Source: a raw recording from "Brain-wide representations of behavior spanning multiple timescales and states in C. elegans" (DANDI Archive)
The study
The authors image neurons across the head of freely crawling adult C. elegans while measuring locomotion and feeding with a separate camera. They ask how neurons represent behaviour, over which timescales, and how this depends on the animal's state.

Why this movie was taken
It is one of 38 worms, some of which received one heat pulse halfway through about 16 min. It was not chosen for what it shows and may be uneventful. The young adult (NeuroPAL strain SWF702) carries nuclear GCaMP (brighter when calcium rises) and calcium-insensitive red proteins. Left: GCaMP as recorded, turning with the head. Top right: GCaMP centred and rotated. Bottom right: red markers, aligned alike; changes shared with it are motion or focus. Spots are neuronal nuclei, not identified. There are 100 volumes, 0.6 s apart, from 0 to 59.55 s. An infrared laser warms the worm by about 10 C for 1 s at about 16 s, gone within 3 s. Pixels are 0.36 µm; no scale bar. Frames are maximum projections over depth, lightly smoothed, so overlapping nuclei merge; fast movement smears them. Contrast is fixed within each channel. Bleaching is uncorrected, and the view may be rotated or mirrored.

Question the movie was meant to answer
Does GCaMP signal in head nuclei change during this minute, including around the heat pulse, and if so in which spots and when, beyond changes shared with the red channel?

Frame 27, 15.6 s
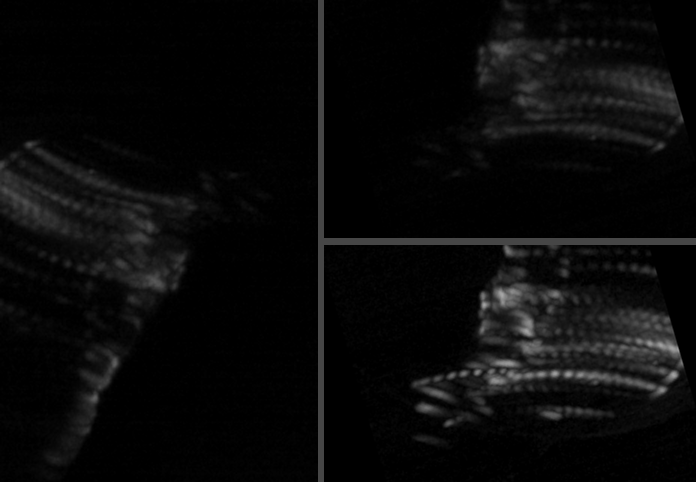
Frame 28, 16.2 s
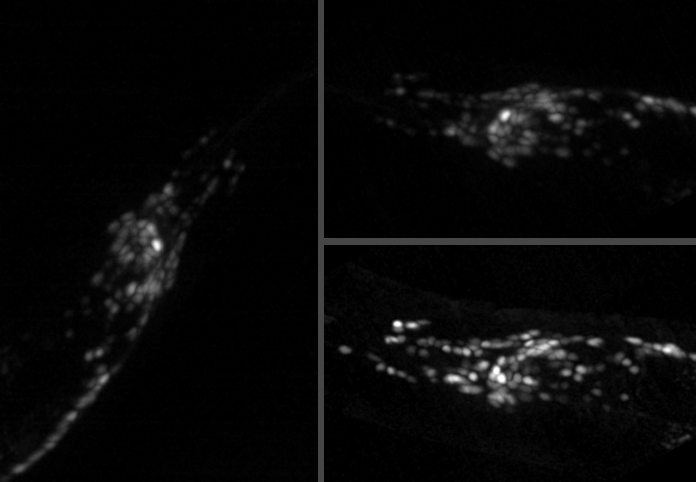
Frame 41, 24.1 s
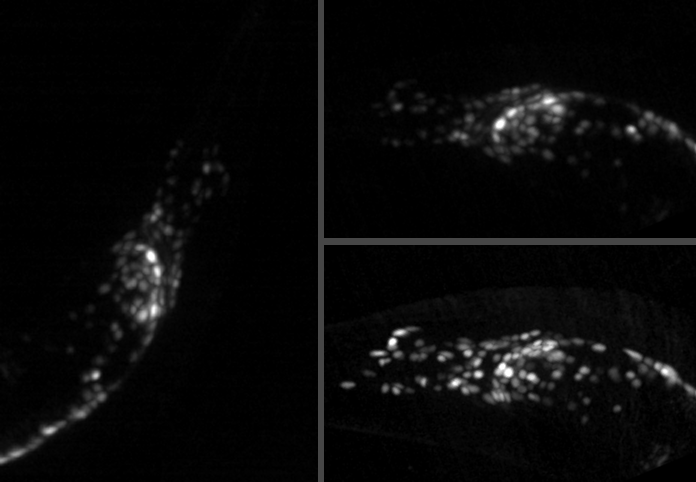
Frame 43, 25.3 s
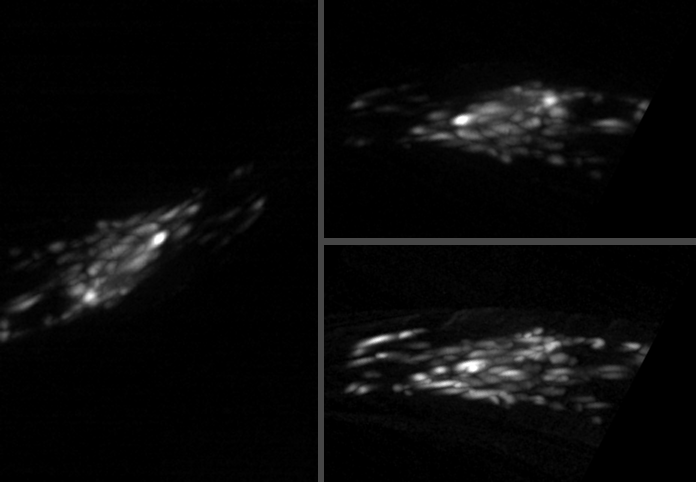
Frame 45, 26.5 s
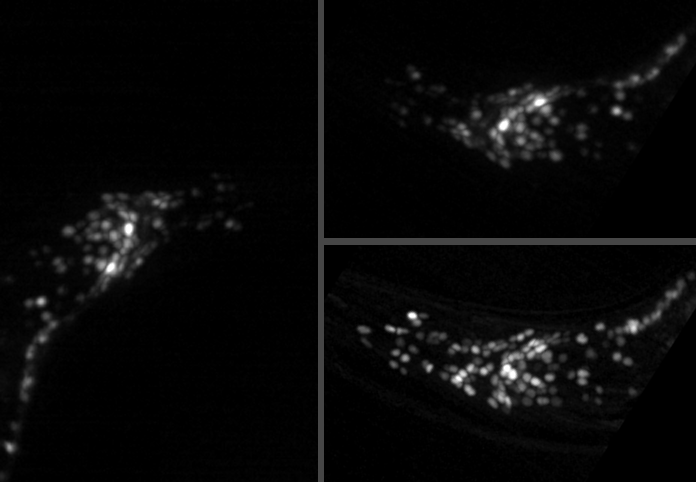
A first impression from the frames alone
Activity passes from one neuron to its immediate anterior neighbour within a single continuous reversal. Seen: the posterior neuron is the brightest in GCaMP from before the lurch until about 23 s. The anterior one climbs smoothly from 16.8 s, overtakes it near 22.9 s and stays bright, while the first falls to about half by 26.5 s. Both are sharp at 21.7, 23.5, 24.1 and 26.5 s, and the red markers do not exchange brightness. Inference: one recorded reversal may contain an early and a late neural phase, with one cell helping to start it and another sustaining it. A single reversal command that switches on and off would not predict a swap some 9 s after the reversal began. Sensor kinetics alone would delay a cell's signal but would not readily make one neuron fall while its neighbour rises during the same behaviour.

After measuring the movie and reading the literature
Two neighbouring neurons swap brightness in one reversal
During one backward crawl of one heated worm, a bright head neuron faded while its neighbour lit up and stayed bright; this happened in one of that worm's three recorded backward crawls and in none of three other worms measured, so it is not evidence of a general two-step reversal programme.

The swap is real, once. In the first of this worm's three reversals, two nuclei seen as separate peaks in the same frames exchange rank. With the display curve undone, the posterior one (A) is 1131 units at 15.0 s, 1401 at 16.2 s, near the display ceiling until 23.5 s, then 759 at 26.5 s and 583 at 27.7 s. The anterior one (B) climbs from 738 at 16.2 s to 1458 at 21.7 s and stays at the ceiling. Red at B does not follow and median GCaMP is nearly flat. Both are clipped at 22.3-23.5 s, so the crossover is bracketed, not timed.

The general reading, that a reversal has an early cell and a late cell, is not supported: the swap appears in 1 of 3 reversals here and in 0 of 3 other worms measured (one reversal each, two heated and one unheated). It is not refuted outright. A rises from 988 to 1200 between 8.4 and 13.2 s, before this reversal, and from 583 to 729 around the second one, although that climb began in the preceding forward gap and went on into the next. At the third it falls.

A's step lies in the interval containing the heat pulse, so a heat-linked transient beside a sustained reversal-type signal is my preferred account, at about 45%. That cause is untested. The backward lurch falls in the same second, one frame there is unusable, A outlasts the warming by several seconds, and only 1 of 2 other heated worms shows a neighbour that rises and fades (780 to 546 in rec_16049373), closer to its partner than here and never brighter. In the unheated worm the main neighbour rises with B. B-like cells ramp in 3 of 3 other worms, but B is also fairly bright in some forward crawling (872-945 here, 1067 in rec_16049373), so calling it AVA is only a guess.

Could processing have made it? The maximum projection could blend nuclei at different depths: red at A is erratic and B's green peak sits slightly off its red nucleus, so I leave about 12% for this. Averaging is light smoothing only and cannot make an exchange. The excerpt is 100 of 1615 volumes, so three reversals are all that can be counted.

The nearest paper opened reports ordered activity in reversals and turns in the same strain (PMC13246447); heat responses and command-neuron activity in one recording are also known (PMC5142811). What is left is a single swap between two unidentified cells. The source paper could not be read; the record has no neuron-level result. NeuroPAL identities and unclipped 3D traces aligned to every reversal in all heated and unheated worms would settle it.

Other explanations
(a) Early and late phases of one reversal, A helping to start it (first reader). For: A rises from about 8 s to 13.2 s before this reversal and at the start of reversal 2; order A then B. Against: the swap occurs in 1 of 3 reversals in this worm and 0 of 3 in other worms; A falls after the start of reversal 3 (867 at 41.5 s to 639 at 42.7 s); A is flat over 13.8-15.0 s. About 15%.

(b) A is a forward-active or sensory cell suppressed once backing is established, with heat irrelevant. For: A is high in forward crawling, 808-907 in the 39-41 s gap, lower in reversal 3. Against: it rises at least 24% in the first seconds of the first reversal and is up slightly in reversal 2. About 25%.

(c) Depth overlap: other nuclei lend brightness to A or B in the maximum projection. For: red at A jumps between 230 and 970, B's green peak sits a few px off the red nucleus. Against: two sharp peaks in consecutive frames and smooth traces. About 12%.

(d) Display clipping. Cannot make B's unclipped rise (738 to 1458) or A's unclipped fall (1329 to 583); it hides the crossover and peaks. About 3%.

(e) One nucleus tracked twice. Excluded by two simultaneous peaks.

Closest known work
Nearest opened: PMC13246447 (passages read). Same strain SWF702; neurons activate in a set order during reversal and turn, SAAV ramps in reversals, RIM activity is aligned to reversal starts. Differs: odour context, identified cells, order concerns turning. What is left as new: only this single heat-bracketed swap between two unidentified neighbours.

PMC5142811 (passages read): whole-brain nuclear imaging with noxious heat; AFD, FLP, AIY and one AWC respond, AVA and AVD are strong and usually active regardless of stimulus. Differs: heat held 20 s, no hand-over described in the passages read.

PMC13661047 (passages read): separate sensory and AVA/RME/SMD clusters.
PMC13277833 (passages read): aversive persistent states; calls AVA, AIB and RIM reversal-promoting; no matching swap in passages read.
PMC6193023 and PMC10770330 (not opened; search abstracts): fast and slow responses within AIB; parallel arms for cooling avoidance. Related in idea only.

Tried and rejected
Automatic tracking in other worms drifted, both markers collapsing onto one cell; hand-seeded peaks were used instead. A GCaMP/red ratio for A was dropped because red there is too variable. In rec_16049377 no neighbour 6-20 px from the B-like cell shows a clear rise and fall. In rec_16049366 the main posterior neighbour rises together with B (315 at 36.1 s to 736 at 46.3 s) instead of leading and fading. Later reversals of rec_16049373 were viewed but not measured; those of rec_16049377 were not examined.

